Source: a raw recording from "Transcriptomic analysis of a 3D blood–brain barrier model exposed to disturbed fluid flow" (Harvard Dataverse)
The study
The authors build a bifurcating vessel in a microfluidic device, lined with human brain endothelial cells (hCMEC/D3) and surrounded by smooth muscle cells and astrocytes in collagen-based hydrogel. They compare regions of disturbed and fully developed flow and test the role of lumican, a matrix proteoglycan.

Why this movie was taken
It is one of a set of permeability recordings, one per stage position, made to measure tracer leakage from vessels with endothelial lumican knockdown, with or without lumican added to the gel. This one is inferred from its file name to be knockdown (siRNA) without added lumican, position 4 of 4. After 24 h of flow, the live vessel is perfused with 4 kDa FITC-dextran at 10 µL/min. Grey is widefield dextran fluorescence; cells are unlabelled. There are 21 frames, about 30 s apart, 0 to 616 s; exposure 1 s; 4.88 µm per pixel, field 3.3 mm. Contrast is fixed (gamma 0.8). The delay after dye start, flow direction, vessel identity and flow region are unknown. The movie is not registered, so whole-field shifts are likely device or stage movement. Widefield imaging mixes in out-of-focus light.

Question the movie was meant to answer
How does dextran fluorescence inside and outside the vessel lumen change, if at all, over about 10 min of perfusion?

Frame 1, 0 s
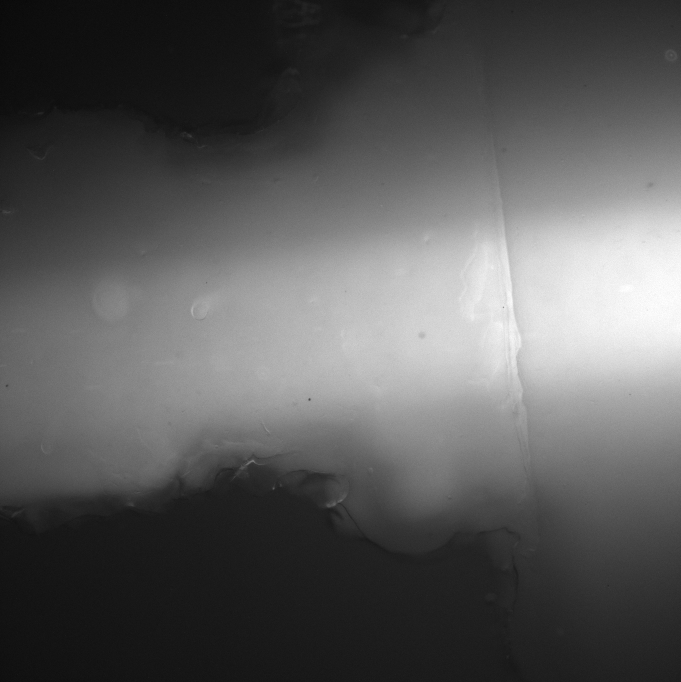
This is an engineered piece of brain vasculature: hCMEC/D3 endothelial cells line a perfused channel, with smooth muscle cells and astrocytes in the surrounding collagen-based gel. Where the endothelium is continuous, tight junctions restrict the paracellular path and should slow 4 kDa dextran. They need not stop it: hCMEC/D3 monolayers elsewhere are only moderately restrictive, probably because claudin-5 is scarce [PMC7449095]. Any tracer that crosses then spreads through the gel by diffusion, perhaps helped by fluid seeping through the wall. Here the endothelial cells probably had lumican, a collagen-binding matrix proteoglycan, knocked down with none added back; the recording asks how readily tracer escapes.

The lumen is already filled with dextran, forming a bright band, roughly 0.8 mm wide, across the field, so we have missed its arrival. Fluorescence also flanks the band, more strongly below it on the left, and stops at a scalloped border that is probably the gel's edge, with dark, tracer-poor space beyond. That flanking signal may be dextran that has already leaked, but out-of-focus lumen light must contribute, and one frame cannot separate them. A seam crosses the vessel, with brighter lumen on its right side; it is probably a gel or device interface rather than a cellular structure. The unlabelled endothelium and its junctions cannot be seen, so barrier integrity must be inferred from how the flanks change.

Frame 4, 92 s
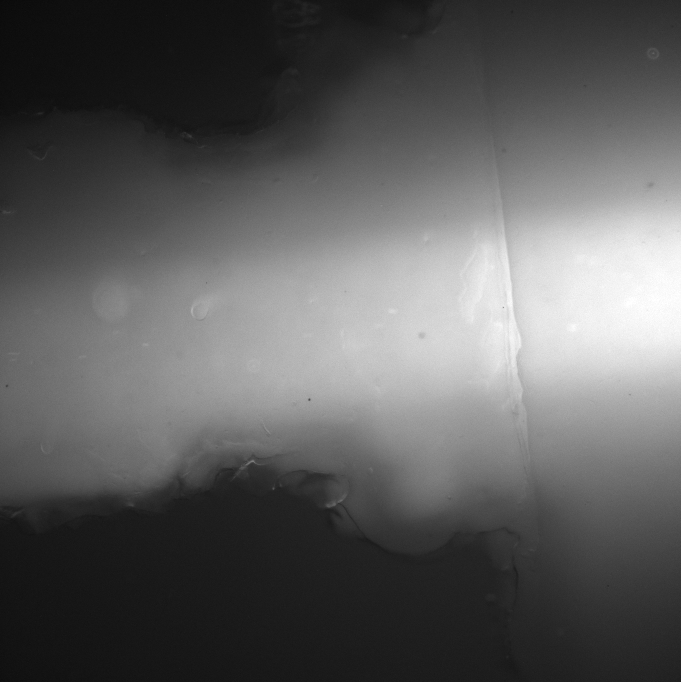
Dextran is already building up outside the vessel. Beyond the seam, fluorescence has risen about 7-9% below the lumen and about as much above it, while the lumen itself has risen only about 1%, so the driving concentration is nearly constant. Because the flanks gain so much more than their light source, direct lumen glare cannot explain most of the rise. Tracer is probably entering the surroundings through the wall, although entry around an interface would also raise the flanks.

The gain is smooth, with no plume to mark a local breach. In 92 s free 4 kDa dextran would diffuse roughly 150 µm, so slow paracellular leakage could supply the rise near the wall. The scalloped border and the dark space beyond it hold nearly steady.

Perfusion continues: small bright specks in the lumen sit in different places in each frame, and some are drawn out along the vessel axis, as expected for particles or detached cells carried by flow during the 1 s exposure.

A ring-like particle above the vessel drifts slowly while fixed features stay put; it probably lies in open fluid rather than gel, so the fluorescence there may not all be within the matrix.

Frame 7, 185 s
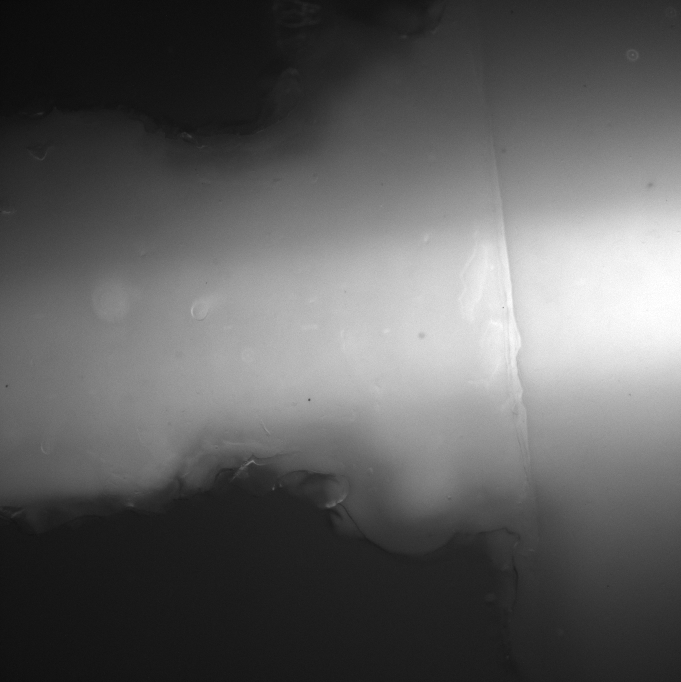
Dextran keeps collecting outside the vessel at a nearly steady pace. Since the start, the flanks beyond the seam have gained about 12% above the lumen and 13-18% below it, and the pocket beside the scalloped border about 15%, whereas the lumen has gained only about 2% on either side of the seam. That mismatch favours tracer accumulating outside over a brighter lumen casting more glare. The gain is greatest just outside both edges of the lumen and fades outward, as expected if the vessel is the source.

The smooth, two-sided gain would fit many leaky endothelial junctions, or tracer entering around the interface, better than one new breach. It does not show whether lumican loss is responsible.

Flow continues to carry fresh specks through the lumen. Above it, the ring-like particle moves steadily along the vessel axis toward the seam, about 100 µm in 93 s. That supports slow fluid motion there, possibly outside the gel, so diffusion may not be the only way tracer spreads.

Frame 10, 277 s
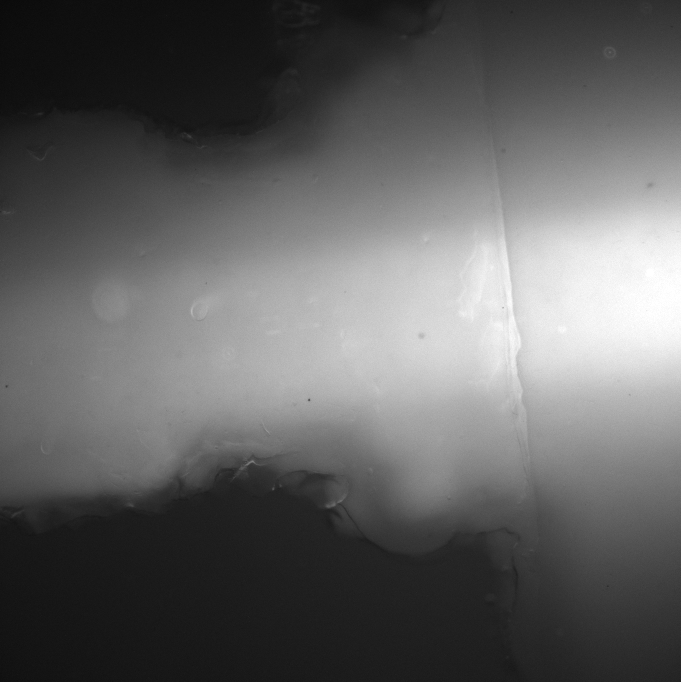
Dextran continues to accumulate around the vessel at almost the same rate. Beyond the seam, the flank is now about 18% brighter than at the start above the lumen and 19-26% brighter below it, against about 3% for the lumen. Glare could supply only a small share of that. The rise remains a smooth gradient with no plume, so the endothelium shows no sign of a new local breach; leakage spread along the wall fits better.

Perfusion remains fast inside the vessel: at 216 s one particle low in the bright signal left of the seam was smeared about 150 µm in a single exposure, consistent with at least 0.1 mm/s. That streak lay where the bright signal has gained little, so that strip is probably still lumen rather than leaked tracer.

The ring-like particle moves another 110 µm toward the seam, and a second near it keeps pace. A similar ring over the lumen also creeps the same way, far slower than the streak. These particles probably ride a separate fluid layer above or below the vessel, so their motion is weak evidence for flow through the gel.

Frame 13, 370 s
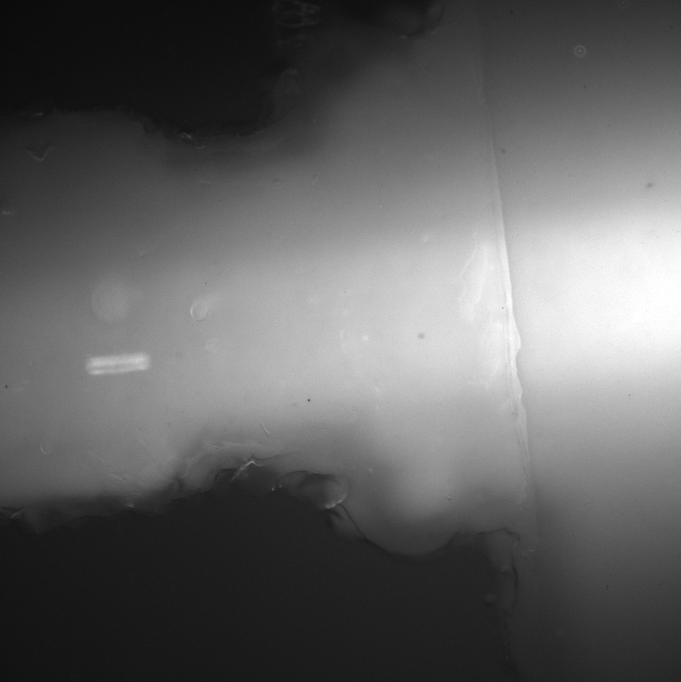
Dextran outside the vessel is still rising while the lumen, its source, is almost constant. Over the last 92 s the flanks beyond the seam gained another 5-8% of their starting brightness, reaching about 23% above the lumen and 25-34% below it, against about 4% in the lumen. That gain is well above frame-to-frame noise and too large for direct lumen glare. It remains smooth, with no plume or advancing front, which fits diffuse leakage along the wall better than a single breach.

Perfusion is brisk. A bright object crosses the lumen before the seam and appears only in the current frame, smeared into parallel lines about 300 µm long by the 1 s exposure. That implies roughly 0.2-0.3 mm/s, close to the mean of about 0.3 mm/s expected if all 10 µL/min runs through one 0.8 mm channel. It could be debris, a detached cell clump or one out-of-focus particle whose rim smeared into paired lines, so it is not evidence of endothelial loss here.

The ring-like particle above the vessel moves about 140 µm toward the seam, somewhat farther than before. At about 1.5 µm/s it is still more than a hundred times slower than the smeared object, so it probably rides separate, nearly stagnant fluid.

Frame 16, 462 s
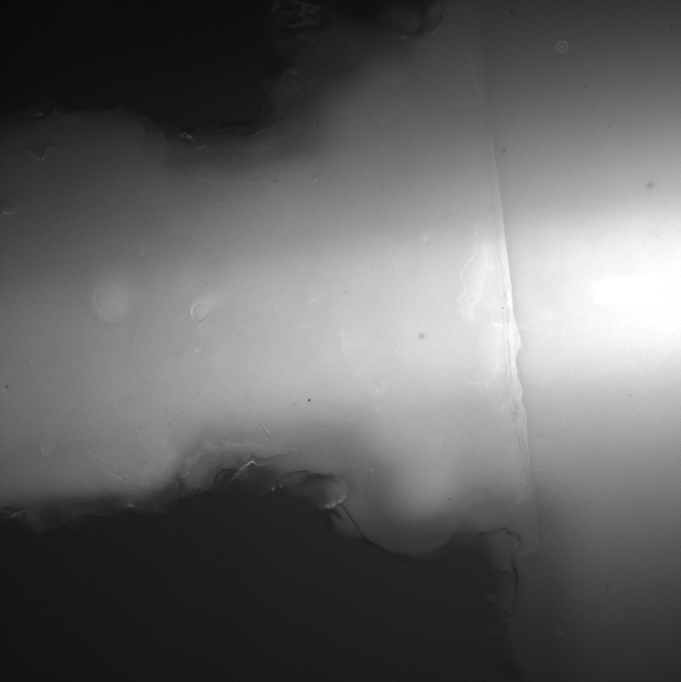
Dextran goes on accumulating around the perfused vessel. Beyond the seam, the flank is now about 30% brighter than at the start above the lumen and 30-42% brighter below it, while the lumen has gained about 5%. The rise is still smooth, without plume or front, so leakage spread along the wall, or tracer entering around an interface, remains more likely than a new breach. Lumen glare can account for only a small part.

Beyond the seam, a larger bright object enters the lumen signal in the current frame only, drawn out over at least about 260 µm along the axis, its far end lost in the near-white lumen. It is probably debris or a cell clump carried by flow during the 1 s exposure, and its brief presence argues against a sudden rise in tracer concentration. Its identity and origin are unknown, so it does not show endothelial shedding.

The ring-like particle drifts about 90 µm toward the seam, at about 1 µm/s, and the faint ring over the lumen creeps the same way. This supports a shared, slow fluid layer outside the main stream, roughly 150-300 times slower than the lumen streak.

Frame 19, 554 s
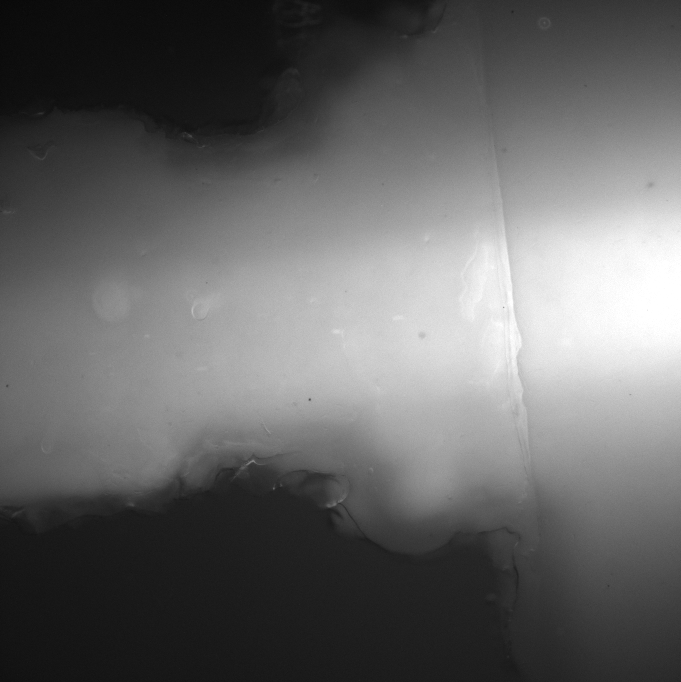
Dextran is still collecting outside the vessel, but no longer evenly. Beyond the seam, the flanks reach about 38% above their starting brightness over the lumen and 35-49% below it, against about 6% in the lumen. Before the seam, the pocket beside the scalloped border has slowed markedly, from about 33% to 35% in 92 s. Tracer loss from the pocket, or fluid moving outside the vessel, could produce that imbalance. No plume has formed, so the endothelium still shows no new local breach.

Lumen signal is back to its smooth profile now that the large object is gone, confirming that it was a passing particle and not a tracer pulse. Flow still carries specks through the lumen. Several leave dashes of only about 50 µm, as similar faint specks did earlier in the movie; they probably ride the slower layers near the wall, so they do not imply weaker perfusion.

The ring-like particle first continues toward the seam, then in the last 30 s moves roughly 90 µm away from the vessel while fixed landmarks shift by only about 4 µm. The faint ring over the lumen moves the same way, by about 150 µm. A shared turn across the vessel axis supports loose fluid outside the vessel, perhaps disturbed within the device, rather than flow through gel.

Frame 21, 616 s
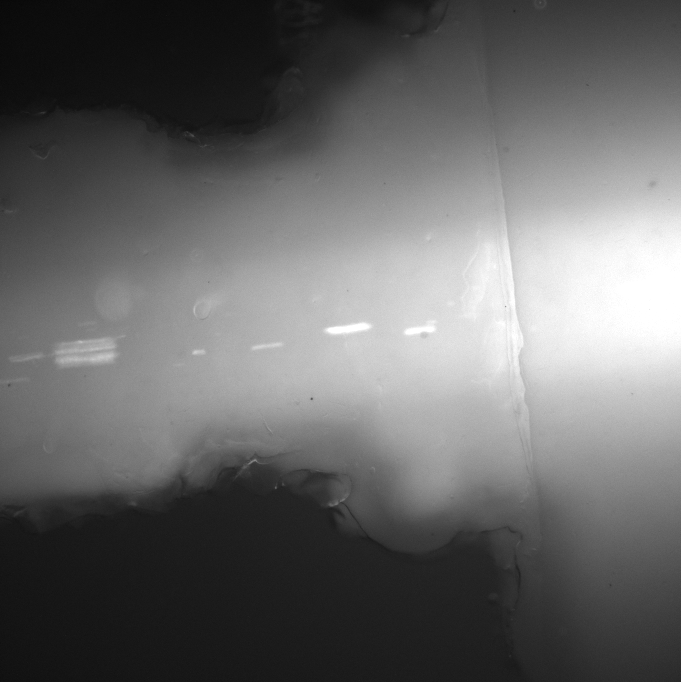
The vessel stays perfused while dextran around it goes on rising, more slowly below the lumen than above it. Over ten minutes the flanks beyond the seam have brightened about 44% above the lumen and 38-53% below it, whereas the lumen has gained only about 6-7%. In this last minute the flank above the lumen gains a further 6% of its starting brightness, while the pocket before the seam has almost stopped gaining. No plume forms. The wall, or an interface beside it, therefore admits tracer diffusely and continuously, and direct lumen glare can explain only a small part. Without a control vessel, the leakage cannot be attributed to lumican knockdown.

A loose train of bright particles, absent 31 s earlier, crosses the lumen before the seam. Their streaks run from about 70 to 300 µm, or 0.07-0.3 mm/s, as expected if particles ride layers at different distances from the wall. The irregular patch against the seam keeps its shape and moves with the whole field, which slides about 12 µm, so the particles show no sign of having come from it.

The ring-like particle moves roughly another 95 µm away from the vessel, mostly in the first 30 s, suggesting that fluid outside the vessel is being disturbed at about the time the device or stage shifts.

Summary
Human brain endothelial cells should line this perfused channel in the gel, their tight junctions slowing tracer escape. The cells are unlabelled, so the dextran reports on the wall only indirectly. Dextran already filled the lumen at 0 s and fluorescence already flanked it. From 0 to 616 s the flanks brightened continuously and smoothly while the lumen hardly changed. Below the lumen beyond the seam, the rise slowed by about a third but did not stop. After about 462 s the pocket before the seam nearly stopped gaining, while the flank above the lumen kept rising. No plume or advancing front appeared, and the space beyond the scalloped border stayed dark.

Flow continued throughout: particles left streaks of up to about 300 µm in 1 s exposures at 370 and 616 s, and a larger object crossed beyond the seam at 462 s. Outside the main stream, ring-like particles crept at about 1 µm/s, then turned across the vessel axis between 524 and 554 s, probably in a separate fluid layer.

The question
Yes, fluorescence changes, mainly outside. By 616 s the lumen had gained only about 6-7% on either side of the seam, apart from passing particles. The flanks beyond the seam had gained about 12-18% at 185 s, 23-34% at 370 s and 38-53% at 616 s (display gamma undone, camera background unknown). The gain was largest just outside both lumen edges. A lumen that brightened by 7% cannot cast 40-50% more glare, so most of the rise is probably added tracer outside. Diffuse leakage through the endothelium fits; tracer entering at an interface, or lying in fluid outside the gel, could also contribute. The missed dye arrival prevents a true baseline and a reliable permeability. Two other positions in the same knockdown series show a similar pattern, but without a control vessel no effect of lumican knockdown can be assigned.

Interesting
1. Beyond the seam, fluorescence rises by about 50% even 1.2-1.4 mm below the lumen, and does so from the first minutes. With a diffusion coefficient near 1.5 × 10⁻⁶ cm²/s in water [PMC3821608], 4 kDa dextran spreads only about 0.4 mm in ten minutes. Light scattered from tracer nearer the wall, earlier leakage or fluid seepage may carry the signal out. Confidence in the distant rise is high, in any one cause low. Test by confocal imaging from before dye arrival, with perfusion pressure varied.

2. Ring-like particles above and over the lumen drift together, more than a hundred times slower than the fastest lumen streaks, then turn just before a field shift of about 12 µm. A neighbouring position shifts similarly at the same point in its recording, so the whole device or stage was probably disturbed. Moving fluid outside the vessel could redistribute leaked tracer and help explain the late imbalance between the flanks. Confidence is moderate for the shared fluid layer, low for redistribution. Test with beads and depth imaging, with that layer sealed or drained.

3. Before the seam, the pocket gains about 36% yet the gain stops at the scalloped border. That border probably limits where tracer can go, as a gel edge or void would. Confidence is moderate. Test by imaging the gel itself in reflectance and comparing with a cell-free channel and control siRNA vessels.

